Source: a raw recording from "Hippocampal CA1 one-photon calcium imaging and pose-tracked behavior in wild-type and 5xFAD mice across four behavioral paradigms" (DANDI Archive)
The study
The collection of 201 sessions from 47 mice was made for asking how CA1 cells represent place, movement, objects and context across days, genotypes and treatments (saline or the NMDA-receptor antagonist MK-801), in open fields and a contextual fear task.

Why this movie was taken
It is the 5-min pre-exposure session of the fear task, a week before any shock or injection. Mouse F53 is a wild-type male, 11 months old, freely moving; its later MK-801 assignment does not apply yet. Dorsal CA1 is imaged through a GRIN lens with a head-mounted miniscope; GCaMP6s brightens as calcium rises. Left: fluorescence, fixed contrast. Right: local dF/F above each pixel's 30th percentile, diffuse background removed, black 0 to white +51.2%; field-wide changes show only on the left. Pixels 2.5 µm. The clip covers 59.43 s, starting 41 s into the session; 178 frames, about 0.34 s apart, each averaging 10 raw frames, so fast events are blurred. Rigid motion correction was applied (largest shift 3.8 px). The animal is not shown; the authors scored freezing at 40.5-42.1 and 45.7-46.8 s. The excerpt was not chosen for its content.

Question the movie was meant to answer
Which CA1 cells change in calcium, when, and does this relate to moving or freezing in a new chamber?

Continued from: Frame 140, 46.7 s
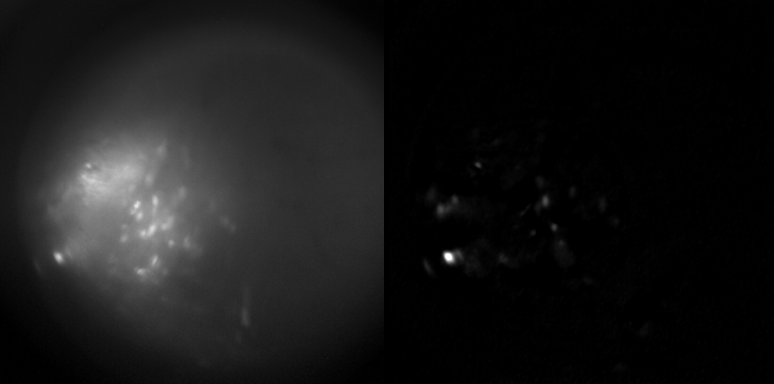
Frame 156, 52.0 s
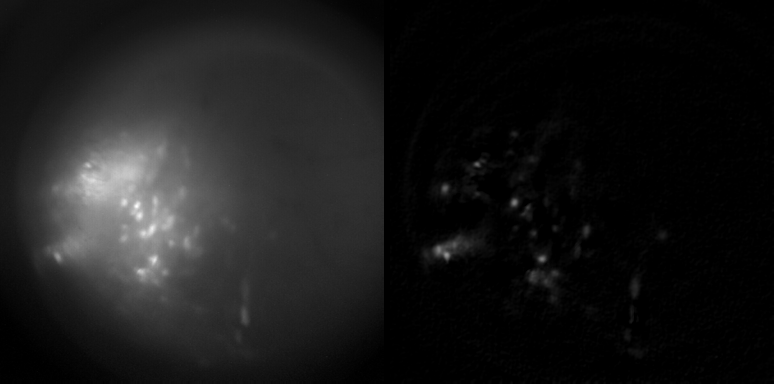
The elongated source fires again after the second freezing bout ends at 46.8 s, then activity passes to neurons near the upper margin. At baseline from 46.3 to 48.0 s, it reaches the display ceiling with its oblique process and streaks by 48.3 s, stays bright to 50.4 s and is at baseline by 52.0 s. Firing between and after the bouts would suit movement dependence, but it began about 1.5 s after freezing ended, and the earlier silences without freezing leave position equally possible.

The lower margin plume flares at 48.0 s, just before that burst, with only a slight rise in the main body, so dendrites or other cells probably contribute. A margin body above it then stays active with a short process from 48.7 to 50.0 s.

The upper cell of the 23.5 s pair reappears at 48.7 s with its inward process; neighbours join by 50.4 s, and by 51.0 s their processes approach one another. They have faded by 52.0 s, another staggered recruitment followed by fast dendritic clearance.

The lower margin cell keeps fading until a plume and adjoining bodies brighten by 52.0 s. The lower cluster rises from 51.0 s, and small central rises begin.

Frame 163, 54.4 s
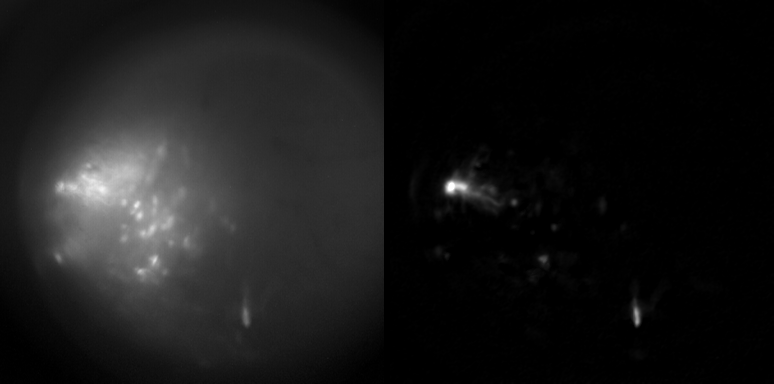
CA1 activity leaves the lower margin and lower cluster, returning first to the elongated source and then to upper-margin neurons. The elongated source, at baseline at 52.7 s, nears the display ceiling by 53.1 to 53.4 s with its oblique process and lateral streaks. These then weaken while its body is still at about half its peak at 54.4 s, fitting another brief burst followed by faster dendritic clearance. With no freezing scored, this off-on cycle further weakens freezing state alone as the explanation; position or local movement speed remains possible.

One compact cell at the upper edge of the central cluster, rising since 51.4 s, peaks at 52.7 s and decays slowly. At the upper margin, a few bodies and a long curved process appear by 53.7 s. Two adjoining bodies strengthen by 54.1 s, then the upper margin cell reaches the ceiling by 54.4 s with the same splayed inward processes as in its bursts at 8.4 and 22.8 s. The curved process fades as it peaks, so it probably belongs to another cell.

The lower margin plume is nearly gone by 52.7 s, before its bodies. The lower cluster peaks around 52.4 to 52.7 s with an inward extension, then subsides, except for one cell that stays modestly raised.

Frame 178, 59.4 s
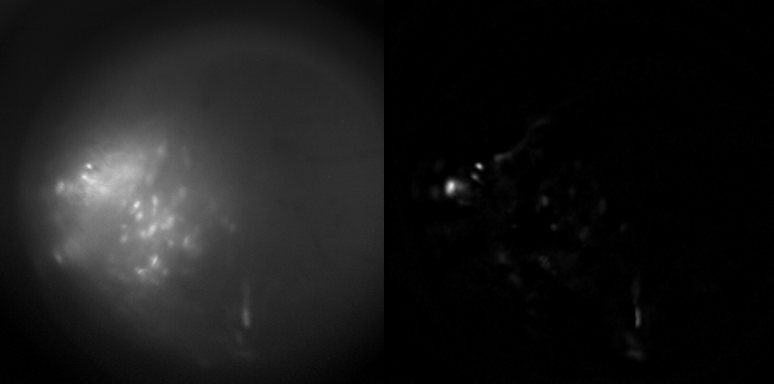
Upper-margin CA1 neurons fire again as a local group, then recover as the clip ends. The upper margin cell dims to 55.1 s, is back near the ceiling by 55.4 s and stays there to about 58.8 s, too long for one burst, so it probably fires repeatedly. A small body just inward of it fires twice, at 55.4 and 57.4 s, each time with a short straight process meeting a long, curved, multi-stranded bundle. A second small body above rises gradually and an adjoining body joins by 57.1 s. The bundle fades after the first event by 56.4 s and mostly after the second by 58.4 s, while the bodies outlast it, again fitting dendritic clearance. The strand left at 59.4 s follows a slightly different course, so another cell may supply it.

The elongated source dips at 55.1 s, fires again with its oblique process at 56.1 to 57.1 s, then declines as a source below it appears. The lower margin stays quiet.

No freezing is scored here. Across the clip, recurring local groups and one repeatedly bursting cell make up most of the activity. That cell was low by the end of both freezing bouts, but its declines began before each, so movement dependence is only a hint, and position remains equally possible without the mouse's path.

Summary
CA1 pyramidal neurons, the likely main source, admit calcium when they fire, especially in bursts; GCaMP6s reports it and outlasts the spikes by a second or more. Throughout, activity stayed sparse and passed between local groups while many cells bright in raw fluorescence changed little. The lower-margin cell was active at 0.0 s and again from 18.1 and 41.0 s. Upper neighbours were recruited in groups, filling inward-running processes, probably dendrites, at 14.4-16.5, 18.8-20.1, 23.5-24.2, 27.5-28.5, 48.7-51.0, 55.4 and 57.4 s. Several were the same cells firing again: a branched arbor (10.4, 18.8 s), a neighbouring pair (14.4, 27.5 s) and an upper-margin cell with splayed strands (8.4, 22.8, 54.4 s). Processes usually faded before bodies, as expected if thin dendrites clear calcium faster. The elongated source fired repeatedly, at 3.0-6.4, 22.8, 24.8, 28.5, 30.9, 33.9, 36.6-39.6, 42.3-44.7, 48.3-50.4, 53.1 and 56.1-57.1 s, probably as one bursting neuron. A broader, modest rise built across the central cluster from 25.9 to 27.5 s. Quieter spells came at 21.2, 31.2-31.6 and 46.3-47.3 s. At the end, upper-margin bodies remained raised and one strand persisted.

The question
Partly. The movie clearly shows which sources change and when, though overlapping cells limit identification and averaging limits onset order. Its link to behaviour is suggestive at best. The elongated source began decaying before the first bout, was near baseline by its end (42.0 s), fired again at 42.3 s as it ended, was falling before the second bout (45.3 s) and restarted at 48.3 s. It also fell silent without freezing (8-22, 35.3, 52.0 s). Against the body-motion index in 2-s steps, it leaned toward movement (rank correlation about 0.4), while the lower-margin cell leaned toward stillness (-0.62, stronger than any time-shifted comparison); that cell's burst at 41.0 s came within 0.5 s of freezing onset, but 18.1 s had none. These rest on few bursts chosen after the fact, and overall activity did not follow motion. Without the path, position remains open.

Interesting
1. The elongated source stays silent from about 9 to 22 s apart from a slight rise near 18.5 s, then fires roughly every 2-6 s. Repeated passes through one place field, running, or intrinsic excitability could explain this; in head-fixed mice, place cells fired less in their fields when still (PMC13400744). Recurrence is well supported, its cause is not. Test: align bursts to position and speed across the session, and look for the same cell in a home cage.

2. Two neighbouring upper cells switch on in the same 0.3-s frame both times they fire abruptly (14.4, 27.5 s). Shared input is possible; because CA1 place cells in freely moving mice showed no local clustering (PMC12933062), chance overlap or optical mixing must be excluded. Confidence is moderate for co-activation, low for shared input. Test: extract sources, compare correlations with distance against time-shuffled data, then repeat with two-photon imaging.

3. The lower-margin plume often brightens with a small body nearer the rim (19.8, 22.2, 25.5, 52.0 s), suggesting that neighbour's dendrites, but at 29.9 and 48.0 s no body rises clearly. This could be local dendritic calcium, neuropil or deeper cells. Confidence is low. Test: sparse labelling with fast two-plane imaging of bodies and dendrites, blocking NMDA receptors or dendritic calcium channels locally.

